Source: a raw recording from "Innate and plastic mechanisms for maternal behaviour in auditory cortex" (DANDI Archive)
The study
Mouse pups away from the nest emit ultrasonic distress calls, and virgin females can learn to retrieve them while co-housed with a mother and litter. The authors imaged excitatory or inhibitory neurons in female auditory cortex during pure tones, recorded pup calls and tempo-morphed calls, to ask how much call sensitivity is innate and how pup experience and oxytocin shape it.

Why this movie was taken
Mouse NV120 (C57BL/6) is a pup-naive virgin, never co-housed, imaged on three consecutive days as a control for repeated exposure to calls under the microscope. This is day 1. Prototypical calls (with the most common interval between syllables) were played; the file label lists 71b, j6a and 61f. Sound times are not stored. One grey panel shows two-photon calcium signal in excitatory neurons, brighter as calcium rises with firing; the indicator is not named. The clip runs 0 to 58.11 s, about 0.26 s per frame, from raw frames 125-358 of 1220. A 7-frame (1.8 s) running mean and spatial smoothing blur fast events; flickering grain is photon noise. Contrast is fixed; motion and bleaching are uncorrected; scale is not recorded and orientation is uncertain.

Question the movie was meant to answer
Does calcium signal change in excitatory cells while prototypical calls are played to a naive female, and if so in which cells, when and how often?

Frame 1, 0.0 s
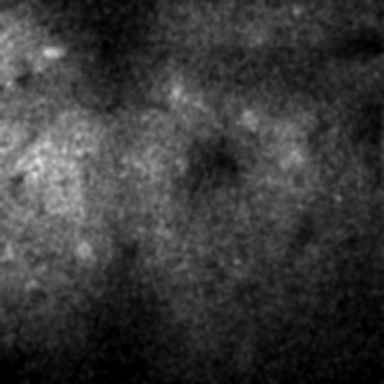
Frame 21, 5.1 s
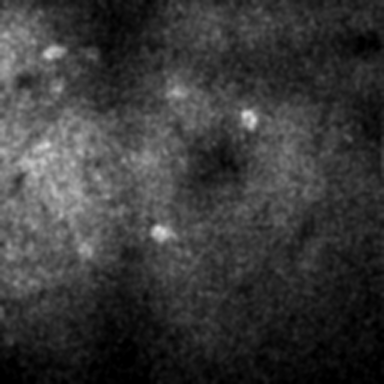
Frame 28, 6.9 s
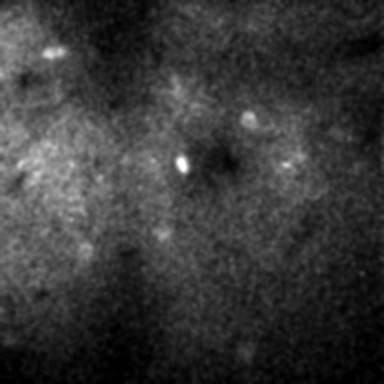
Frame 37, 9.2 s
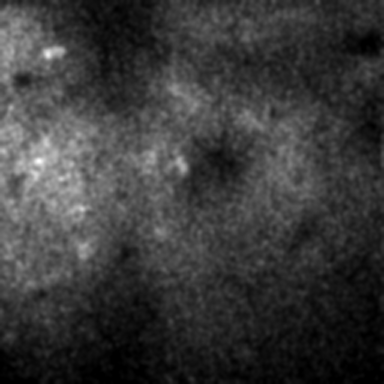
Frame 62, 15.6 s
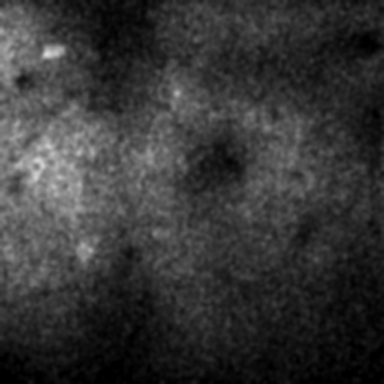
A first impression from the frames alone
Broad neuropil activation repeats about every 10.2 s, five times in a naive female. The notes record crests near 9.5, 19.6, 30.0, 40.2 and 50.2 s. The opening dimming fits the tail of an earlier crest. The spacing is about 40 frames, and the summary reports weaker rises at the same point of that cycle in another recording of this field, so a fixed playback schedule is the likely cause. That would mean pup calls reliably reach this tissue without pup experience, while somata rarely follow. The period is also close to 0.1 Hz, the known range of slow vasomotion, and vessels border this tissue, so light absorption by a pulsing vessel is a rival the notes do not raise.

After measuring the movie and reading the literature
Neuropil brightens every 40 frames during pup calls
In one female mouse that had never met pups, a patch of auditory cortex tissue brightened in five of five 10.24-second cycles and, more weakly, at the same point of the recording clock in two other recordings of her; a fixed call schedule is the likely cause, but sound times were not stored and no silent recording was available.

The test that would settle this cannot be run: sound times are not stored, and there is no silent session, calcium-independent channel or behaviour record. Three other mice did not show the effect.

What is seen is firm. In NV120, a female with no pup experience, upper-right neuropil brightened in five of five cycles by 14-23%, and by 12-21% with bright and variable spots masked. Cycles agree at mean r 0.91 in the best block; 22 of 64 blocks pass p<0.01. The left neuropil joins at about 5% but has off-clock crests too. The 7-frame mean blurs crests; it cannot make a 40-frame period. Only this excerpt of the recording was available.

Crests sit at phase 5 of a 40-frame count from the start of the raw file. In two other recordings of this mouse the same phase ranks first of 40 by folded rise. Crests fall on it in 5 of 5 cycles (with six off-clock crests) and, on day 2, in 4 of 5. Day 2 is weak: whole-field p 0.33 and one negative cycle. A free-running vascular rhythm need not restart with each file. The fitted onset, within a frame of a multiple of 40, and roughly 1.3 s of drive suit one playback per 40 frames. That is inference.

Light leak and laser change fail because the raw rise is 17 units in two regions, 2.8 in the bright centre and under 1 in the lower field. In-plane motion is under 0.75 px, and image structure is unchanged at crests, though the one steady bright cell was 5% dimmer then. Haemodynamic changes near 1% in GFP controls (PMC12119086) are too small to be the main cause. Vessel areas also rise 6-7%, and top-vessel width peaks just after the crest, so a minor vascular part remains possible.

'Somata rarely follow' needs narrowing. One of 58 spots outside the patch is locked, a soma active in four of five cycles. Both spots inside the patch are locked, though they may not be somata. Neuropil and out-of-focus cells cannot be separated, and no dissociation is shown.

'Pup calls reliably reach this tissue without pup experience' therefore holds, at most, for one mouse, declines across recordings, and is not shown to be specific to calls. The archive abstract already says naive virgins respond to prototypical calls; the paper could not be opened. The nearest paper opened, PMC5830453, shows call-tagged cells in naive mice. What is left is a spatially restricted, clock-locked neuropil signal: ordinary in kind, useful for recovering the likely playback schedule.

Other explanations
Spontaneous 0.1 Hz vasomotion (about 3%). Against: same phase in three recordings; narrow-band noise at 0.098 Hz with an assumed 0.03 Hz width matched the cycle correlation in 0.3% of runs. For: vessel-bordering tissue and the right period; band depth correlates 0.38 with the trace, top vessel width -0.13, dark patch width -0.26, all crude.
Stimulus-locked haemodynamics as the main cause (about 5%). Against: GFP controls change near 1% (PMC12119086), far less than 12-21%. For: top-vessel width folds with the cycle (79 to 87 px, peak a few frames after the crest) and the trace dips after some crests, so a minor part is possible.
Motion or focus (about 3%). Against: in-plane shift under 0.75 px, r -0.21 and 0.17; image structure in the left field is 0.742 at crests and 0.740 between (r 0.05), and two dark spots keep their contrast. For: the steady bright cell is 5% lower at crests (220 against 232, r -0.12), and the dark spot at the right edge deepens (0.468 to 0.408, r -0.47), expected if its surround brightens.
Light leak or laser change (about 2%). Raw rise 17 in UR and left, 2.8 in the bright centre, 0.9 lower right, 0.5 lower left: neither equal amounts nor equal fractions.
Sound-evoked arousal or movement of the mouse rather than auditory drive, and response to any sound instead of pup calls: not testable; these lie inside the 85%.

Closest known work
Nearest opened: PMC5830453 (passages): pup ultrasonic calls tag more auditory cortex cells than silence in naive mice as well as mothers. Same: calls reach naive cortex. Different: labelled somata, not neuropil or trial timing.
PMC8387235 (passages): bulk GCaMP6s photometry of auditory cortex in virgins with pup calls, growing with co-housing. Same: pooled tissue calcium. Different: no spatial map, co-housed mice.
PMC12119086 (passages): haemodynamic changes near 1% in two-photon GFP controls; used to size a rival.
PMC11538960 (passages): L2/3 cell responses to ultrasonic calls in young mice, neuropil subtracted.
PMC5614559: opened, no match for 'neuropil'. PMC7677212: not available.
Left as new: a patchy neuropil-level signal locked to a 40-frame clock in one naive mouse, and the likely recovery of that clock.

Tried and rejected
Whole-field folding at 30-60 frames: uninformative, longer periods score higher by chance. Crest counting across mice: too permissive where crests are frequent. Light leak, laser change, in-plane motion and focus as main cause: rejected. Vessel-width proxies: noisy, do not settle a minor vascular part. Processing: a 7-frame mean lowers and widens crests but cannot create a 40-frame period or its phase in separate files; contrast is fixed within each movie; the excerpt limits the test to five cycles and could flatter it, since other parts of the 1220 frames were not available. Off-clock events at 13.8 and 56.6 s have maps unlike the crests (r -0.47 to 0.23, against 0.14 to 0.43 among crests), a modest separation.

